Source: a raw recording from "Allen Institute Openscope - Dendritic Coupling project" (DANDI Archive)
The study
Awake, head-fixed mice, free to run on a wheel, watch Gabor-patch sequences and natural movies, whose patterns are violated in later sessions. A dual-beam two-photon mesoscope records two depths of visual cortex at once, to study coupling between apical dendrites and cell bodies.

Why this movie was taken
It is one of many recordings and was not chosen for what it shows; this session has no violations. Female mouse 662470 (Rbp4-Cre;Camk2a-tTA;Ai93, 84 days old), posteromedial visual area (PM), GCaMP6f in layer 5 pyramidal neurons (brighter when calcium rises with activity). Left: nominal depth 19 µm, aimed at apical dendrites. Right: 355 µm, aimed at cell bodies. A bright cell can ghost at the same spot in the other panel. Blank screen 0 to 9.8 s, then Gabor sequences to 50.2 s (four 0.3 s images and 0.3 s blank, every 1.5 s). Mean running speed is 0 except 5, 3, 1 and 1 cm/s in successive 2.5 s bins from 25 to 35 s. Excerpt of 160 frames, about 0.31 s each, three raw frames (9.5 Hz) averaged, so single images are barely resolved. Motion-corrected and denoised by the authors; fixed contrast, set separately per panel, gamma 0.7. Scale not recorded; orientation may be rotated or mirrored.

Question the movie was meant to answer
How does activity in the dendritic and somatic planes behave during a blank screen and regular Gabor sequences, and are the two related?

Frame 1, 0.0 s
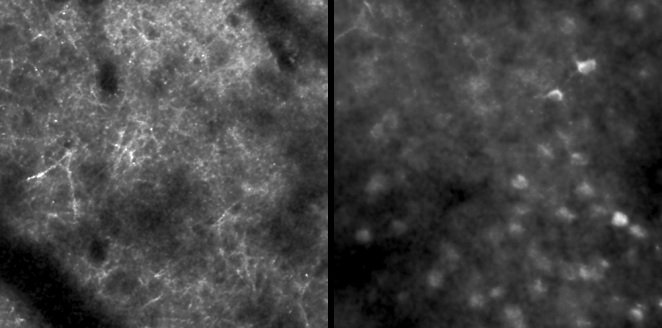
Layer 5 pyramidal neurons in area PM are being sampled at their two ends. Their cell bodies sit deep, and each sends an apical dendrite up to layer 1, where it branches into a tuft. In other work, tufts receive much long-range feedback, while basal and perisomatic dendrites receive more local and feedforward input. Back-propagating spikes can carry somatic activity upward, and dendritic calcium spikes can drive the soma into bursts. Comparing the two planes under a blank screen and then predictable Gabor sequences asks how closely these compartments follow each other, though a tuft and soma seen here need not belong to the same cell.

The mouse is now still, facing a blank screen, so any activity is spontaneous. In the superficial plane, fine processes form a dense mesh, with one forked branch and a small cluster of segments standing out by GCaMP6f signal. Unlabelled blood vessels leave dark bands and spots; the large one probably also shadows the tissue below, where the deep plane is dark. In the deep plane, a few somata are bright among many dim ones. One frame cannot tell whether these are firing or simply hold more indicator or resting calcium.

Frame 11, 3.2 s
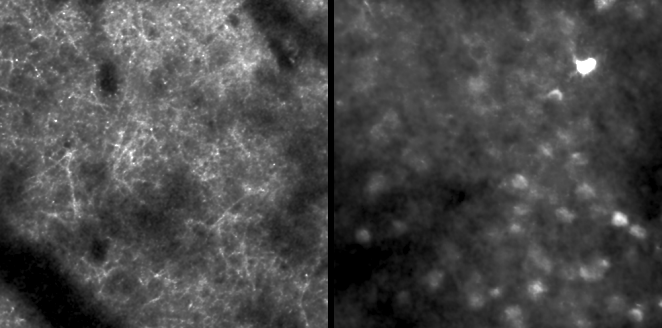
One deep neuron has just fired spontaneously, probably in a burst of spikes: its soma stays steady until 2.5 s, then fills with calcium within one sample and is brightest at 3.2 s, saturating the display and revealing the start of its dendrites. Voltage-gated channels opened by spikes would admit calcium this quickly. Its bright neighbour does not follow, and only a few other somata, one at the field's edge and one among the deeper cluster, brighten modestly, so somatic firing under the blank screen is sparse. The diffuse background, however, swells faintly at both depths and peaks at the same moment. That is probably neuropil calcium from a weak shared input, although a brief change in excitation or focus could look similar.

The tuft shows a separate event. One arm of the forked branch, bright at the start, fades within about a second while the other arm stays visible, so the first arm was probably finishing a calcium transient and the second owes more of its signal to resting indicator. The fade could reflect a local dendritic event or unequal spread of a back-propagating spike. When the soma flares, no comparably strong tuft response appears, but its own tuft may lie outside this plane.

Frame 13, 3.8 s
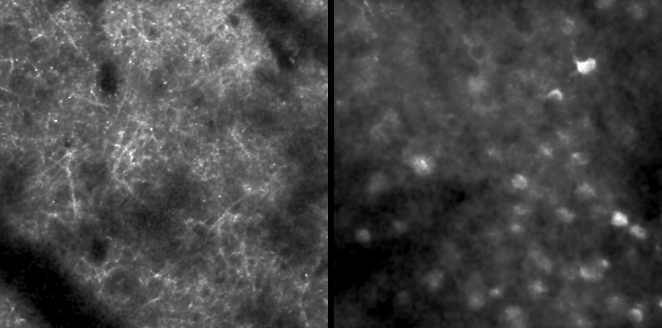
A second deep neuron is now firing spontaneously as the first begins to recover. The newcomer, near the shadowed region, is barely distinguishable at 3.2 s, appears at 3.5 s and is brighter by 3.8 s, so calcium is still rising, probably from several spikes. The first neuron stays saturated at 3.5 s and then dims slightly, as pumps and buffers start to outpace calcium entry. The soma at the field's edge fades from 3.2 s and the one in the deeper cluster peaks at 3.5 s before fading, suggesting weaker bursts.

In the tuft plane, a branch below the central cluster and segments around a second branch point light up together at 3.5 s and have mostly faded by 3.8 s. The surrounding mesh is already subsiding from its faint swell and does not shift, arguing against tissue movement. Thin dendrites clear calcium faster than somata, so a brief dendritic spike or back-propagating burst is plausible. Its timing matches the second soma's onset, but the soma in the deeper cluster is also bright then, and one coincidence cannot establish that any of them belongs to the same cell, or which compartment led.

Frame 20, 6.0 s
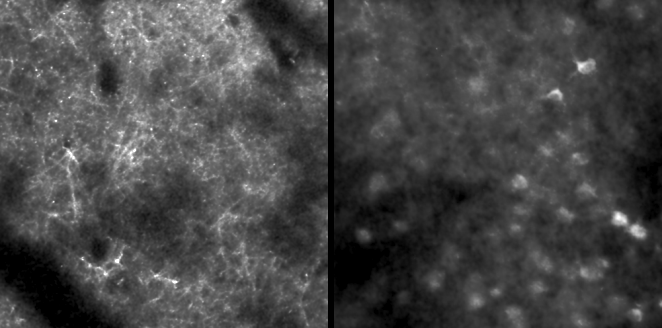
Layer 1 dendrites have just fired together in a sudden, spatially selective calcium event, after about two seconds in which both depths mostly recovered. The second soma falls sharply by 4.1 s and is almost lost in the background by 4.4 s, as expected if a short burst ended and calcium was pumped out. The first soma dims more slowly, through about 5 s, perhaps because its larger load took longer to clear; earlier saturation hid its true peak.

At 6.0 s, branches beside the lower vessel, a nearby separate segment and the top of the long process above them brighten sharply, having been faint at 5.7 s. The segments may share a parent tuft, which would fit a dendritic spike or a back-propagating burst, or several tufts may have received common input. In the same frame, the dimmer soma of the deep side-by-side pair brightens while its partner changes little. That overlap is suggestive, but 0.31 s sampling hides which came first, and no link between these dendrites and that soma is traced.

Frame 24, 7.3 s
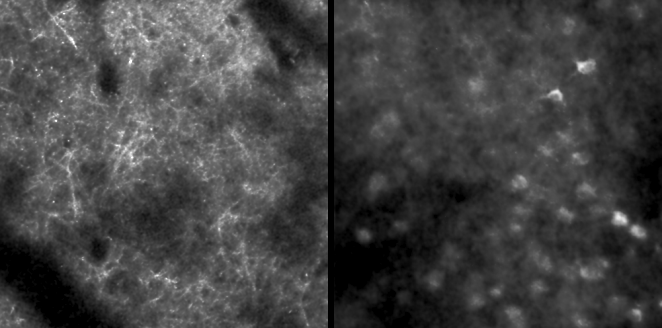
The lower-right soma of the side-by-side pair completes a spontaneous burst: calcium that was rising at 6.0 s peaks above its partner's level at 6.3 s, then drains through 7.3 s. The partner stays steady, so this cell probably fired alone. The dendrites beside the lower vessel stay bright through 6.3 s and largely fade by 6.6 s. Their earlier strong signal and the later somatic peak do not show that dendrites led, since a large soma accumulates and clears calcium more slowly. The top of the long process has already dimmed by 6.3 s, hinting that it belongs to a different tuft or had a shorter event.

A separate dendritic event then appears at 6.9 s, when a branch at the field's corner, a spot near the upper vessel and a segment near the lower one flare, all mostly fading by 7.3 s. No soma flares comparably. This could be dendritic spikes, or back-propagation from cells outside the deep field.

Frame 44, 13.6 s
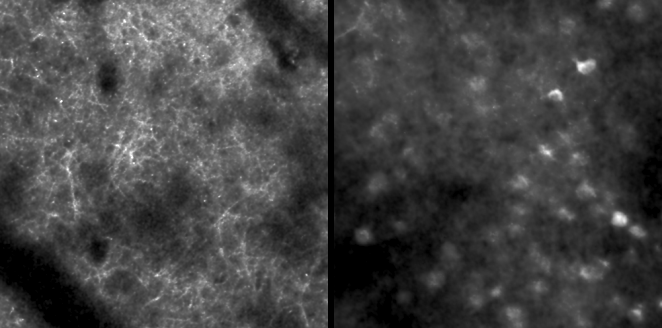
Gabor sequences begin at 9.8 s without recruiting either plane broadly; sparse firing continues in single deep neurons. Both somata of the upper bright pair fill while the screen is still blank, the brighter one, which flared at 3.2 s, by 7.9 s and its lower-left neighbour by 9.2 s. Both stay high across the change of stimulus and return near their earlier levels by 11.4 s, so the images did not start these bursts. The brighter one then fires again, alone of the two, at 12.3 s.

A soma just above the shadowed region is a better candidate for a visual response. Barely visible at 9.8 s, it is bright from 10.4 s, peaks at 10.7 s and has faded by 11.4 s. It does not respond to the second or third sequence, so it could have responded to stimulus onset, adapted, or fired by chance. At 13.3 s a different soma, midway across the field, brightens.

The layer 1 branches still lit at 7.3 s clear by 8.2 s, and none flares strongly through 13.6 s. For these somata the tufts may lie outside this plane, or their spikes may not have invaded them strongly enough to detect.

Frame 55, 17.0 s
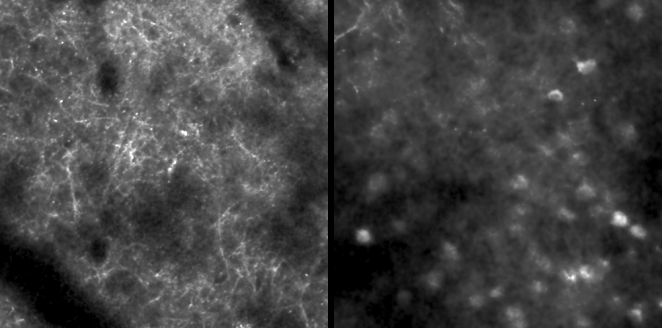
A deep neuron at the edge of the shadowed region fires two bursts, and the same layer 1 branches light with each. This is a different cell from the one bright at 10.4 s. Its dim soma fills with calcium between 13.9 and 14.5 s, loses about three-quarters of that rise by 15.5 s, then refills at 16.1 s and drains again. In layer 1 a curved branch and a few short fragments brighten at 14.2 to 14.5 s, dim, and light along the same path at 16.1 s. They lie well to one side of the soma, so ghosting is unlikely. Repetition in both compartments makes one parent cell likely, linked by back-propagation or a dendritic spike; 0.31 s sampling hides the order. The bursts fall in a closing blank and early in a sequence, so neither is tied to stimulus onset.

Dendrites in the deep corner also fire at 14.2 s but not at 16.1 s, so they probably belong to another cell. The far upper corner soma peaks without an obvious partner at 15.5 s.

By 17.0 s a deep soma and a forked, probably dendritic, profile beside it brighten as short central layer 1 segments flare, a further overlap seen once.

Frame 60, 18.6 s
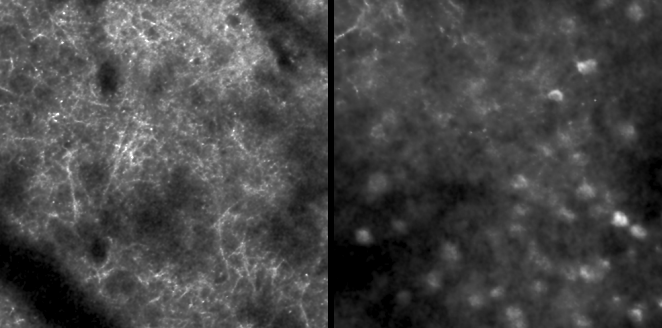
A new, brief burst appears in a single deep neuron while layer 1 activates a different branch, as the cells bright at 17.0 s recover. A dim soma near the deep field's outer edge rises by 17.7 s, peaks at 18.0 s and is nearly back by 18.3 s. A long branch between the upper vessels follows the same course, lighting along its length. This overlap involves a different soma and branch from those at 14.2, 16.1 and 17.0 s, and falls midway through a Gabor sequence. Back-propagation within one cell or shared input could explain it; neither a lead nor a connection is resolved.

The central layer 1 segments of 17.0 s lose about two-thirds of their rise by 17.4 s, while the forked deep profile still glows, and it clears by 17.7 s. Thinner dendrites near the surface may clear calcium faster than a thicker one at depth, as in other V1 layer 5 neurons, where somatic signals are slower than dendritic ones (PMC6974354). The neuron beside the shadow keeps draining after its second burst. By 18.6 s, a small cluster of layer 1 spots brightens without an obvious somatic partner.

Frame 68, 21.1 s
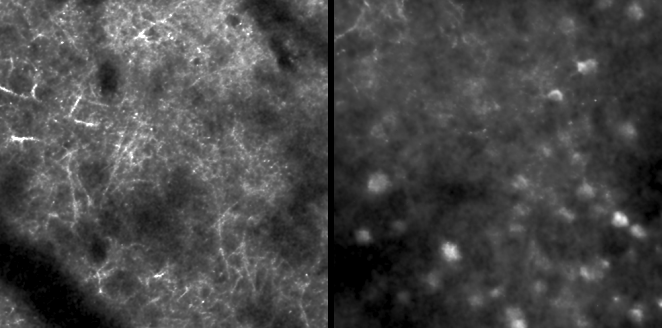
The two depths now show their strongest overlap so far. The layer 1 spots of 18.6 s peak at 18.9 s, when a broad, soft glow, probably an out-of-focus soma, appears in the deep field. By 19.6 s a layer 1 branch fills along its trunk, side arm and apparent distal segments, a spread that fits a dendritic spike or back-propagated burst better than isolated synaptic input. The deep corner dendrites brighten too, as does the far upper corner soma, which is already fading at 19.9 s. That soma also fired at 15.5 s without this branch, so the match is uncertain.

A neuron at the lower field edge follows: it saturates at 19.9 and 20.2 s, as a second long layer 1 process and a branch beside the lower vessel light at 19.9 s. Their shared timing suits one cell, though no connection can be traced. These dendrites fade before the soma, supporting faster dendritic clearance.

At 21.1 s, scattered layer 1 segments and two somata near the shadowed region rise together. Both main episodes fall about 0.8 s into their sequences, but with different cells and branches, so shared drive, stimulus timing or chance all remain possible.

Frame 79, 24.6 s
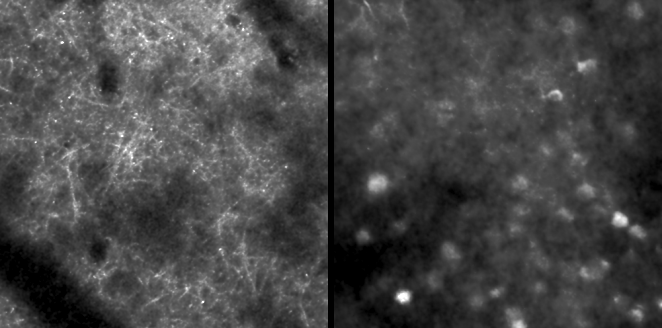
The paired event of 21.1 s grows, peaks and then separates by compartment. Both somata near the shadowed region gain calcium through 21.5 s, so spiking probably continued, and are falling by 21.8 s. Most of the layer 1 segments peak with them at 21.5 s, but others low in the field, and one at the top of a long process, are brightest at 21.8 to 22.1 s. This stagger suggests more than one tuft, or repeated events, rather than one simultaneous spike. By 22.4 s nearly all these dendrites have cleared, whereas the somata still hold calcium; the lower one drains gradually through 24.0 s, again fitting slower somatic clearance.

A quiet spell follows in both planes. Then a small, previously dim soma below this pair saturates between 24.0 and 24.6 s, probably with a burst, and the upper soma of the pair refills part way at the same time. Layer 1 has no comparable flare: the tufts may lie elsewhere, or spikes may not have invaded them strongly. The bursts fall late in a sequence or in its blank, before any recorded running, so neither image onset nor locomotion readily explains them.

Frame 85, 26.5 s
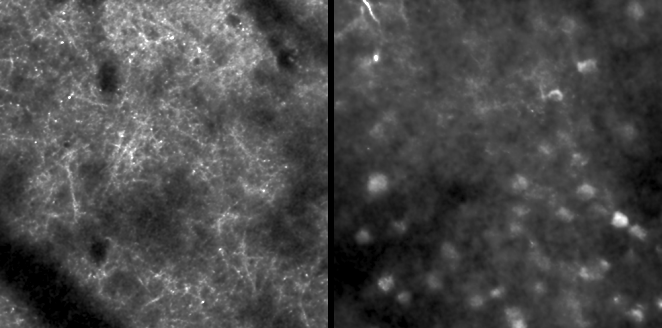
Activity passes to a different deep neuron and to deep dendrites as the mouse begins a running period, with no broad recruitment of either plane. The small soma that saturated at 24.6 s clears most of its calcium by 25.2 s, so its burst was short. Its close neighbour then fires: barely visible at 25.6 s, it peaks at 26.2 s and is slightly dimmer by 26.5 s. Dendrites in the deep corner and a compact spot below them brighten together from 26.2 s and are strongest at 26.5 s. The spot could be a dendrite crossing the plane, perhaps from the same cell. They differ from the corner dendrites that fired at 14.2 and 19.9 s.

In layer 1, a short central segment peaks at 26.2 s, in the same sample as this soma, and is mostly back by 26.5 s. A shared burst would fit, but so would common input or chance, and a thin process beside the upper vessel brightens only weakly and gradually. Running averages 5 cm/s over this bin, but its exact onset is unknown, so arousal or locomotion may contribute without being shown to trigger these cells.

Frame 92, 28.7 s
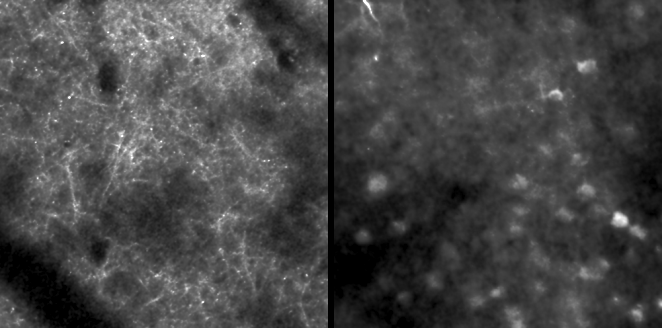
The dendrites in the deep corner fire again about 1.5 s after their last event, and the compact spot below them repeats with them. Both weaken by 27.1 s; by 27.8 s the dendrites are strongly lit, with extra fine branches visible, and the spot has returned. Both then fade through 28.7 s. Repeating together makes a shared parent cell more likely, though common input would also fit. Both events begin in a sequence's closing blank and peak as the next sequence starts, but two repeats during running cannot separate visual timing from movement or chance.

The nearby soma that peaked at 26.2 s does not join the repeat. It loses most of its calcium by 26.8 s and stays near background, so it probably fired one brief burst and is not the dendrites' obvious source.

Layer 1 shows no comparable event. The long process below the central cluster becomes slightly clearer at 28.1 s and stays so, a small step without decay that looks more like a slight change of focus than a calcium transient. Most bright somata hold steady or drain, so running still brings no broad recruitment.

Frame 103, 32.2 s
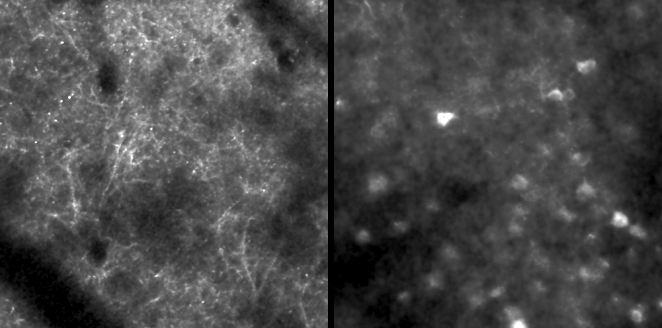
A deep neuron and its likely layer 1 dendrites fire together for a second time. Both depths are quiet through 30.3 s as the deep corner dendrites finish clearing. By 30.9 s the lower-edge soma that fired at 19.9 s saturates, while the same long layer 1 process and the same branch beside the lower vessel light along the same paths. Neither compartment flared in between. Their different lateral positions argue against ghosting, and the repeat makes one parent cell likely. The dendritic rise is about twice as large as at 19.9 s and the soma stays saturated for longer, which a longer burst back-propagating into the tuft would predict; a dendritic spike driving the soma would also fit. The dendrites lose most of their rise by 31.6 s, while the soma stays saturated for about a second.

Other cells fire without such a partner: a ring-shaped soma, with GCaMP6f around a darker nucleus, brightens briefly at 31.6 s, and another soma saturates at 32.2 s, neither with a comparable layer 1 flare. Running is slowing. The bursts at 19.9 and 30.9 s fall at different points in a sequence, so image timing does not explain the pairing.

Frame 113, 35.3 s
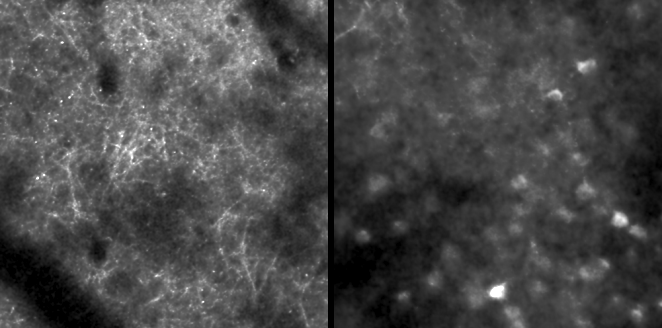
A forked layer 1 branch fires a strong dendritic calcium event while the deep field shows no matching flare. At 33.1 s both arms and their junction saturate together, having been only faintly lit at 32.8 s, and by 33.8 s they are back near baseline. This fork lies low in the field, far from the fork seen at the start, whose arms stay unchanged. No deep soma begins to rise in that sample. In other V1 layer 5 neurons almost every tuft event is also seen in the soma (PMC6974354), so the parent cell probably lies outside the deep field, though a local dendritic spike would also fit.

Deep neurons meanwhile take turns. The soma saturated at 32.2 s loses most of its calcium by 33.1 s, while the lower-edge soma drains more slowly. Other somata brighten briefly at 32.5, 33.8 and 34.4 to 34.7 s; the last is probably the small one that saturated at 24.6 s, and again no strong layer 1 branch accompanies it. A previously dim soma saturates at 35.3 s as modest central layer 1 segments brighten. In the deep corner, the dendrites that fired at 14.2 and 19.9 s begin to glow faintly.

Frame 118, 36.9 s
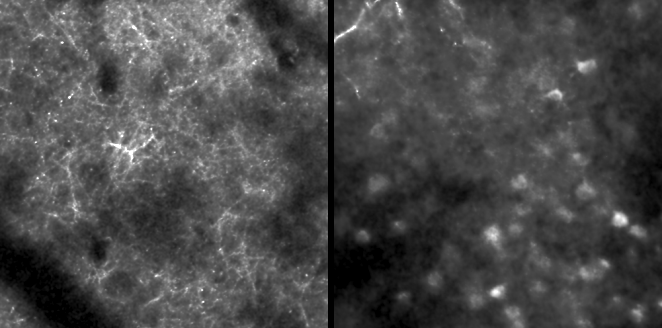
Layer 1 now produces two separate dendritic events, and the second coincides with a burst in a deep soma. A short process near the lower vessel and a central branch fill with calcium at 35.7 s, peak at 36.0 s and have mostly faded by 36.3 s. The small soma already saturated at 35.3 s, one sample before these dendrites rose, drains slowly over the same period, so it could share a burst with them, though no link is traced.

At 36.9 s a differently shaped set of central arms lights from a common junction, with finer segments farther up, just as a dim soma near the shadowed region brightens. Neighbouring tufts probably interweave in the central cluster and fire separately. Back-propagation or shared drive would fit.

In the deep corner, the dendrites that fired at 14.2 and 19.9 s refill strongly from 36.6 s with their own small spot. They are a different set from those active at 26 to 28 s, so at least two sets of dendrites, from two cells or from branches of one, cross this corner. Running has stopped, and this set also fired before it began, so it does not need locomotion.

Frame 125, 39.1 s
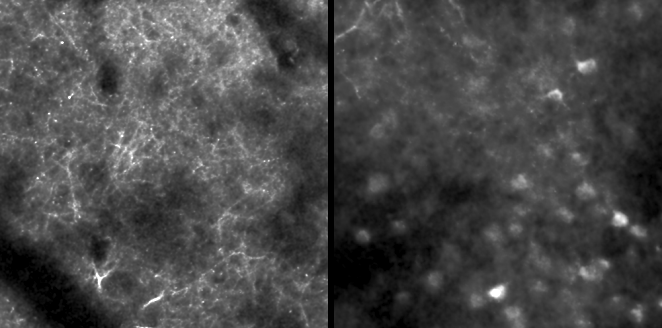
A layer 1 dendritic event and a deep somatic rise begin together, but the pairing is imperfect. At 38.8 s a compact branch beside the lower vessel and a long process ending in thin distal segments fill with calcium together, after only faint signal at 38.5 s. By 39.1 s the thin segments have weakened while thicker stretches stay bright, as faster clearance in fine dendrites predicts. The vessel-side branch is shaped differently from those that fired beside this vessel at 6.0 and 30.9 s, so several tufts probably cross here.

A lower soma, the one saturated at 35.3 s, starts to rise at 38.8 s and peaks at 39.1 s, a lag that slower somatic signals could explain. It also fired at 37.5 s with no comparable layer 1 flare, so the same cell could back-propagate variably, or the two are unrelated. The different shapes and peak times argue against ghosting, despite similar positions. The 37.5 and 39.1 s peaks fall 0.7 to 0.8 s into successive sequences, too few to show visual locking.

The central arms and the soma near the shadow stay bright through 37.2 s and fade together by 37.5 s, while the deep corner dendrites weakly repeat at 38.5 s.

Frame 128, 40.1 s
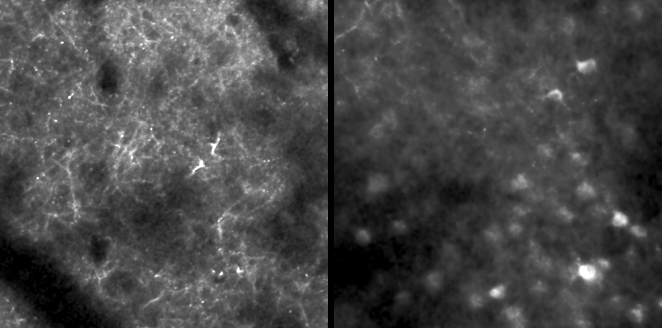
A deep neuron and a separate set of layer 1 dendrites now fire together, another strong overlap between planes. Within one sample, the soma below the side-by-side pair goes from its resting glow at 39.8 s to saturation at 40.1 s, probably through a burst, while its close neighbour barely changes. In the same sample, two short branching segments, a process below them and a few compact spots fill with calcium in layer 1. The spots lie almost above this soma, so one parent tuft is plausible. Ghosting could touch the nearest spot but not the distant segments. Back-propagation, a dendritic spike or shared input would all fit, and their order is hidden.

The previous event clears as before: the vessel-side branch and long process lose most of their signal by 39.4 s, while the lower soma is still draining at 39.8 s. The new burst falls just after a sequence begins, unlike the previous two, which further weakens the idea of a fixed visual phase.

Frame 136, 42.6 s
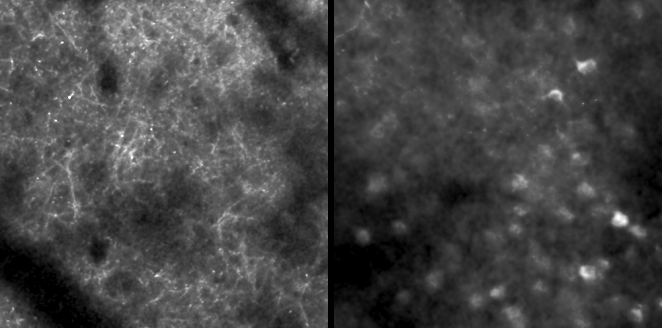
The soma below the side-by-side pair and its candidate layer 1 dendrites keep gaining calcium together at 40.4 s, so spiking probably continued after 40.1 s. The soma saturates far more strongly, revealing the stumps of its dendrites, while the two branching segments also intensify. This shared growth makes one cell's burst more plausible, without proving the link. Those segments have cleared by 41.0 s, whereas the soma drains through 42.6 s until a darker nucleus shows again.

The brighter member of the pair fires by 41.0 s, with no comparable layer 1 flare then, and recovers slowly; its neighbour stays steady. The deep corner dendrites brighten in the same sample and fade.

At 41.3 to 41.7 s, a short layer 1 process where a compact spot lit earlier fires alone. The lower soma is falling, so this could be a local dendritic spike or a neighbouring tuft. A ghost is unlikely, since nothing appeared there at 41.0 s, when that soma was brighter.

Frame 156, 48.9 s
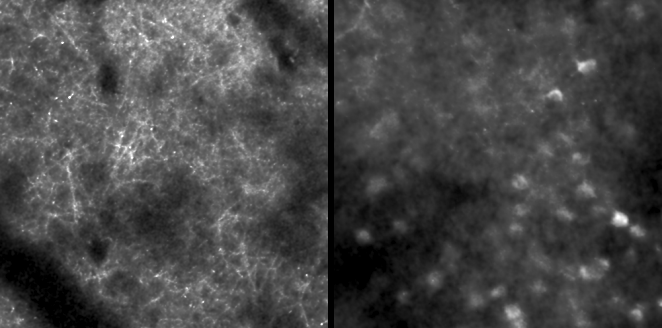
A deep soma and a central layer 1 branch fire together here, after the deep corner dendrites repeat while the mouse is still. By 44.8 s calcium fills the corner process that fired at 36.9 s, plus a short segment below it and another beside it; all are back near baseline by 45.8 s. This set also fired before the mouse ran, so its activity does not depend on locomotion. No layer 1 branch flares comparably at 44.8 s. A small branched layer 1 segment low in the field lights at 45.8 to 46.1 s without a deep partner.

At 46.7 s a soma just inside the lower edge starts to brighten, and at 47.0 s it saturates. It is a neighbour of the lower-edge soma that fired at 19.9 and 30.9 s, and the long layer 1 process paired with that cell stays quiet. Instead a short central branch follows the new soma, faint at 46.7 s, bright at 47.0 s and gone by 47.6 s. One parent cell or shared input would fit, but this overlap is seen only once. The soma drains through 48.9 s, while the soma below the side-by-side pair has returned near its resting ring.

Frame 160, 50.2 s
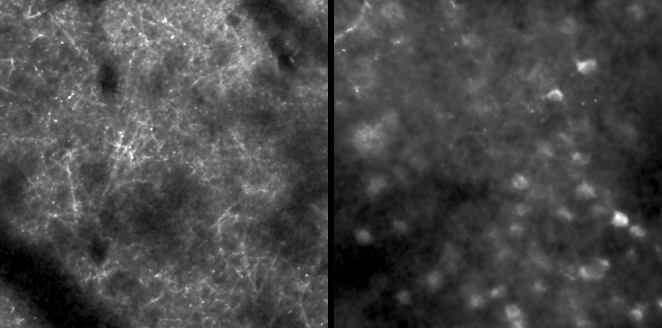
A deep neuron, probably lying just above or below the imaged plane, fires beside the shadowed region, while a layer 1 branch at the field's corner fires with it. The broad, soft glow, much wider than a focused soma, appears at 49.5 s, peaks at 49.9 s and eases by 50.2 s; it showed more weakly at 44.2 s without a layer 1 flare. The V-shaped branch is already strong at 49.5 s and mostly clears by 50.2 s. Faster dendritic handling could explain that offset within one cell's burst, but no connection is traced.

The deep corner dendrites and their small spot refill at 50.2 s as the V fades, so ghosting is unlikely despite their similar location. They fire in a sequence's closing blank, another phase again.

Over this excerpt, both planes stay sparse before and during the Gabor sequences. About half of the layer 1 episodes begin in the same sample as a deep somatic rise, roughly three times what chance alignment gives, and two soma and branch pairs repeat. Coupling is therefore likely, although no dendrite is traced to a soma and shared input could add to it.

